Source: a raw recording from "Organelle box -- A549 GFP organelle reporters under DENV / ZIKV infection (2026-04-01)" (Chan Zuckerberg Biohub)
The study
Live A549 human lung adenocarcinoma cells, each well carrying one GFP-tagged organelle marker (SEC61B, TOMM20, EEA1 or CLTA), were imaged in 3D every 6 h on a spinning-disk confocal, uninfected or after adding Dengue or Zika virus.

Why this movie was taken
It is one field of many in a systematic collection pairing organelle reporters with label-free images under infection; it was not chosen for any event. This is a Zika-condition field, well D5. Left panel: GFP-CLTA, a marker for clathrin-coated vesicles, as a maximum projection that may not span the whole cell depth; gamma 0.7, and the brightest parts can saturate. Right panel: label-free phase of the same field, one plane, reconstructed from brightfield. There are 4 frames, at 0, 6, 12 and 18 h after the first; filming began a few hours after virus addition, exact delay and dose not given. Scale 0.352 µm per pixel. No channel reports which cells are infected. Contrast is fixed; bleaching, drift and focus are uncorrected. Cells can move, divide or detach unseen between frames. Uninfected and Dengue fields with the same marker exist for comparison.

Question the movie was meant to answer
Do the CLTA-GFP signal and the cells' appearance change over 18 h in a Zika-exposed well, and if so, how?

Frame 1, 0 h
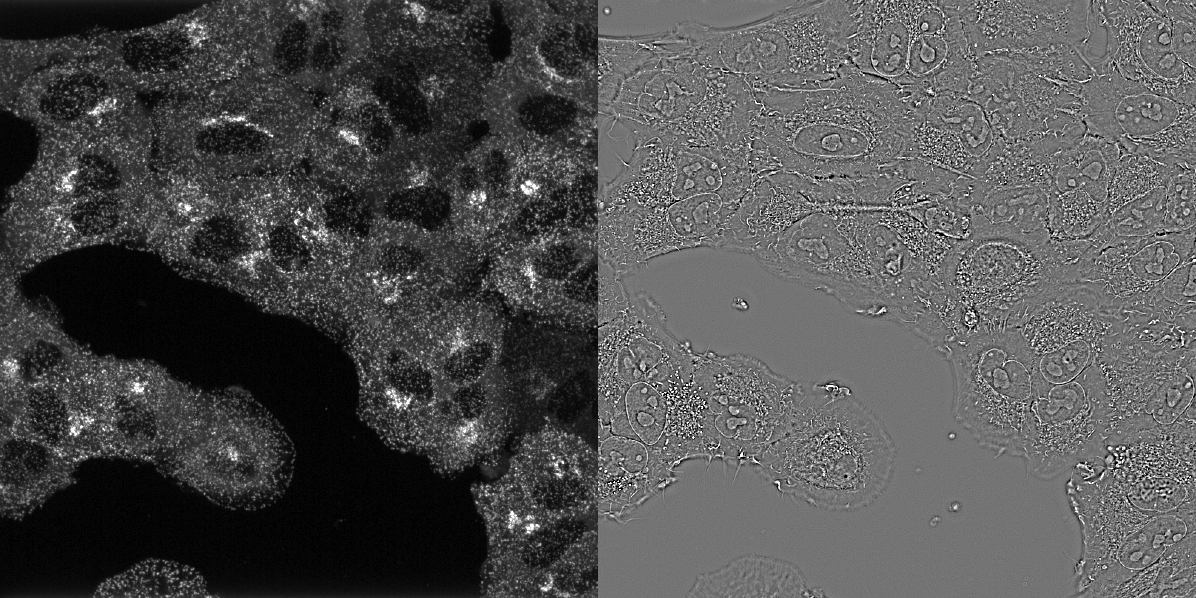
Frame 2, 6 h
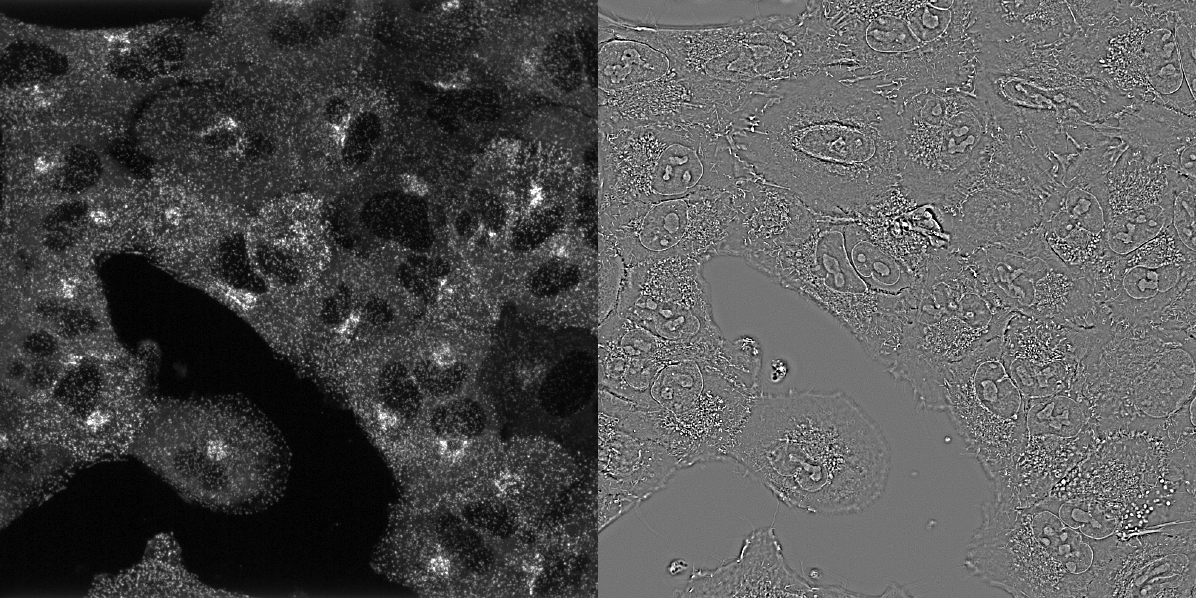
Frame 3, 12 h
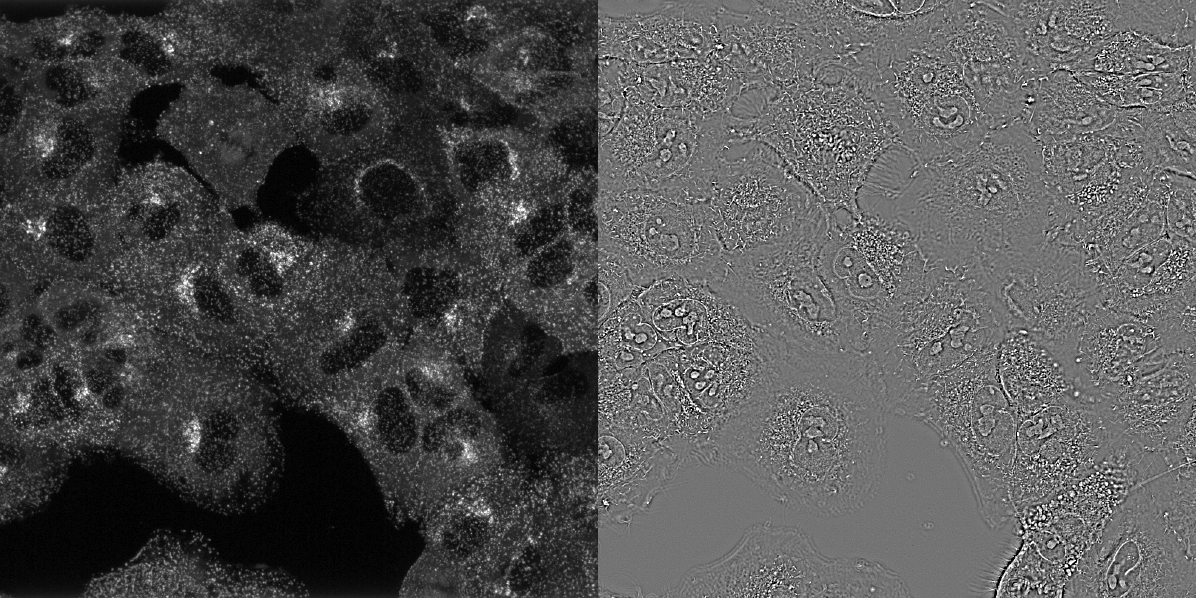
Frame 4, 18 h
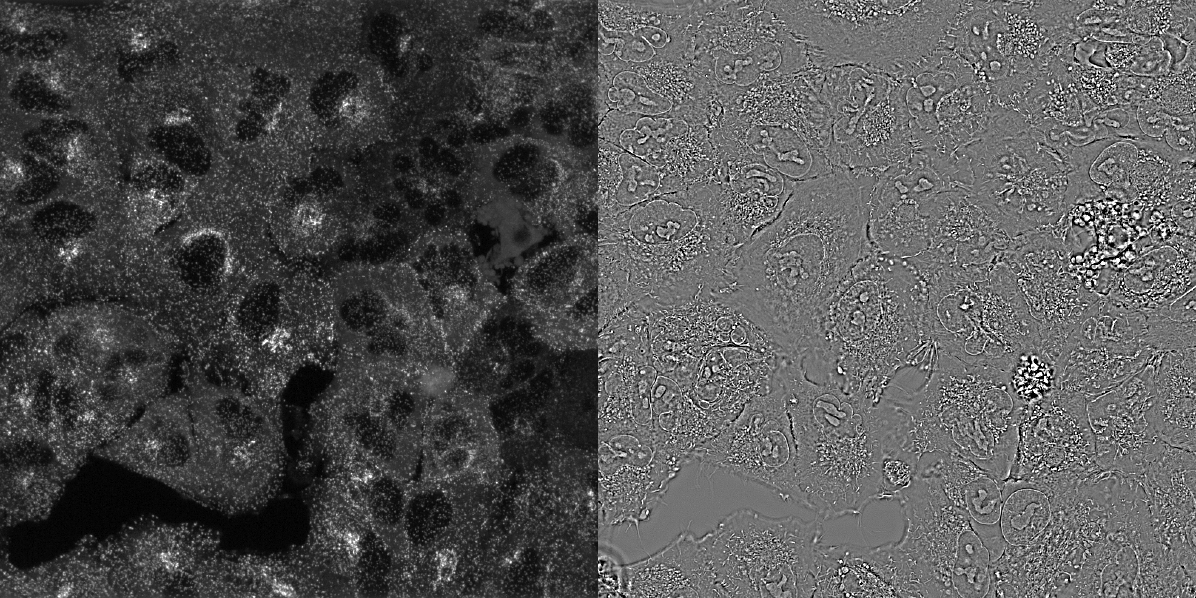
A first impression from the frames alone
Possible conversion of one large nucleus into about ten small GFP-poor compartments around a single clathrin cluster within 6 h. At 12 h a dim cell here has one large, smooth nucleus partly wrapped by GFP-CLTA. At 18 h, close to that position, a dim cell holds about ten rounded GFP-poor profiles crowded around one juxtanuclear cluster. The profiles are smaller than neighbouring nuclei and carry overlying puncta as nuclei do. If this is the same cell, six hours is long enough for a failed mitosis in which scattered chromosomes each rebuilt an envelope, giving a multimicronucleated cell. The single cluster would then mean that the Golgi and endosomal sorting centre reassembled as one unit although the nucleus did not. ER-derived vacuoles, lobulation without mitosis, apoptotic fragmentation, or a different cell moving in remain possible. Virus-linked spindle defects are known from other cells, but cancer cells also missegregate chromosomes without virus.

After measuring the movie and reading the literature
Crowd of small nucleus-like bodies in one cell
In a Zika-exposed dish, the place held at 12 h by a dim lung cancer cell with one large nucleus is held at 18 h by a dim cell with about eight small nucleus-like compartments, seen once in six movies; whether it is the same cell, whether the compartments hold DNA and whether a failed division made them could not be tested.

One cell, in one of six movies, carries this finding. The decisive tests could not be run: there is no DNA, envelope or viral marker, and the cell is unseen for six hours.

At 12 h a flat, dim cell has one smooth nucleus of about 280-297 µm² with GFP-clathrin spread as a partial ring. At 18 h a dim cell in nearly the same place holds about eight (seven to ten) rounded GFP-poor profiles, mostly 18-59 µm², around a granular zone with a weak clathrin cluster. Drift and saturation are negligible.

The profiles are probably small nuclei. They exclude GFP as fully as nuclei do (12.7-17.5 against 34-54 in cytoplasm), two of eight overlap nucleolus-like bodies, and none has a vacuole-like outline. Against this, six show no clear nucleolus, no envelope is visible, and the overlying puncta match cytoplasmic density. Maximum projection cannot turn filled cytoplasm dark, but if it misses part of the cell depth, vacuoles could look as dark as nuclei, and stacked cells could be merged; one phase plane cannot exclude this.

Identity is likely but open. Position, dimness and three landmark neighbours fit, and no multi-profile cell lies nearby at 12 h. But dimness is not unique, and an elongated nucleus of 163-204 µm² about 20 µm away, with its own clathrin cluster, has no certain parent. It may be the old nucleus or a sister cell. Either weakens the reader's "single cluster around ten compartments".

Failed mitosis is inferred, not seen. The ragged phase body in the 12 h nucleus is no more contrasted than ordinary nucleoli, and the nucleus still excludes GFP sharply. A true metaphase elsewhere in the frame shows that mitosis is recognisable here.

None of five other movies shows a comparably clear case, Zika fields included, while lobed or binucleate cells occur without virus. The search was not specific enough for a rate. One cell of unknown infection state says nothing about Zika.

The nearest paper opened reports multipolar mitoses and micronuclei in Zika-infected neural progenitors, with a chromosome marker and counts; slippage to highly multinucleated or micronucleated cells is also known. The record reports none of this. What is left as new is a single unmarked A549 example.

Verdict: a real picture, probably a multimicronucleated cell, of a known kind, with its cause untested. The archive's 3D stack and predicted-nucleus channel would be the next check.

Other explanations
These overlap, so the numbers need not sum to 1.
1. Different cell: the 12 h nucleus survives as the elongated nucleus at (375,248), about 20 µm away (163-204 µm², GFP 11-18, nucleolus-like bodies, own CLTA cluster), and the multi-profile cell moved in. For: that nucleus has no clear 12 h parent. Against: it is smaller than 280-297 µm², and no 12 h source of a multi-profile cell is visible. About 0.25.
2. Abnormal division into two dim daughters, one with many small nuclei and one with the elongated nucleus. For: two CLTA clusters, 29k and 33k, from 97k. Against: no border or midbody resolved. About 0.2. It would keep the mitotic origin but break the "undivided cell, one cluster" claim.
3. ER-derived or other vacuoles. For: virus condition, no DNA marker, 6 of 8 without nucleoli, and a projection that may not span the cell. Against: nuclear-level darkness, no vacuole-like phase outlines, no large nucleus left in the crowd. About 0.12.
4. Apoptotic fragmentation. Against: the cell stays flat and unlike the collapsing neighbour. About 0.07.
5. Lobulation without mitosis, or stacked cells. Lobed nuclei are common in all conditions; the profiles lie up to about 28 µm apart on both sides of a granular zone. About 0.1.
6. Zika as the cause: untested; one cell of unknown infection state, and milder nuclear abnormalities occur in uninfected fields.

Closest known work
NEAREST: PMC5180086 (opened): Zika-infected human neural progenitors filmed every 10 min show multipolar mitoses, laggards and micronuclei above mock. Same kind of outcome; it differs in cell type, H2B marker, 24-72 h window and statistics. Left as new here: only a single unmarked A549 example with a clathrin reporter.
PMC5303270 (opened): Zika gives extra centriolar foci and multipolar spindles in HeLa and CHME-5, not multipolar spindles in RPE-1; the abstract reports similar phenotypes with Dengue in HeLa. No A549.
PMC4562906 (opened): slippage after prolonged mitotic arrest produces highly multinucleated cells; oncogenic Ras, no virus.
PMC5711930 (opened): multiple nuclei and micronuclei just after slippage; drug-induced.
PMC6199859 (opened): polynucleated A549 under staurosporine, no significant fraction untreated.
PMC8834581 (opened): Golgi unlinked in G2, dispersed in mitosis, rebuilt afterwards; nothing on multimicronucleated cells in the passages read.
PMC7381349 (opened): Zika organelle remodelling; no multinucleation in the passages returned.
PMC10941482 (abstract only): forced mitosis with an intact Golgi gives multipolar spindles and binucleation.

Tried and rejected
Automated count of small-profile clusters in six movies: finds the target but also lobed and neighbouring nuclei, and small-profile number rises with crowding, so no rate by condition is claimed. Phase texture as a test for chromosomes: clump SD 45, plate 62, nucleoli 44 and 64, not discriminating. Puncta density as a test for nuclei: profiles equal cytoplasm, not supportive. Smoothed GFP lines between the two CLTA clusters: dominated by dark profiles, no cell border resolved. Summed area: rises from about 290 to 380 µm², not diagnostic.

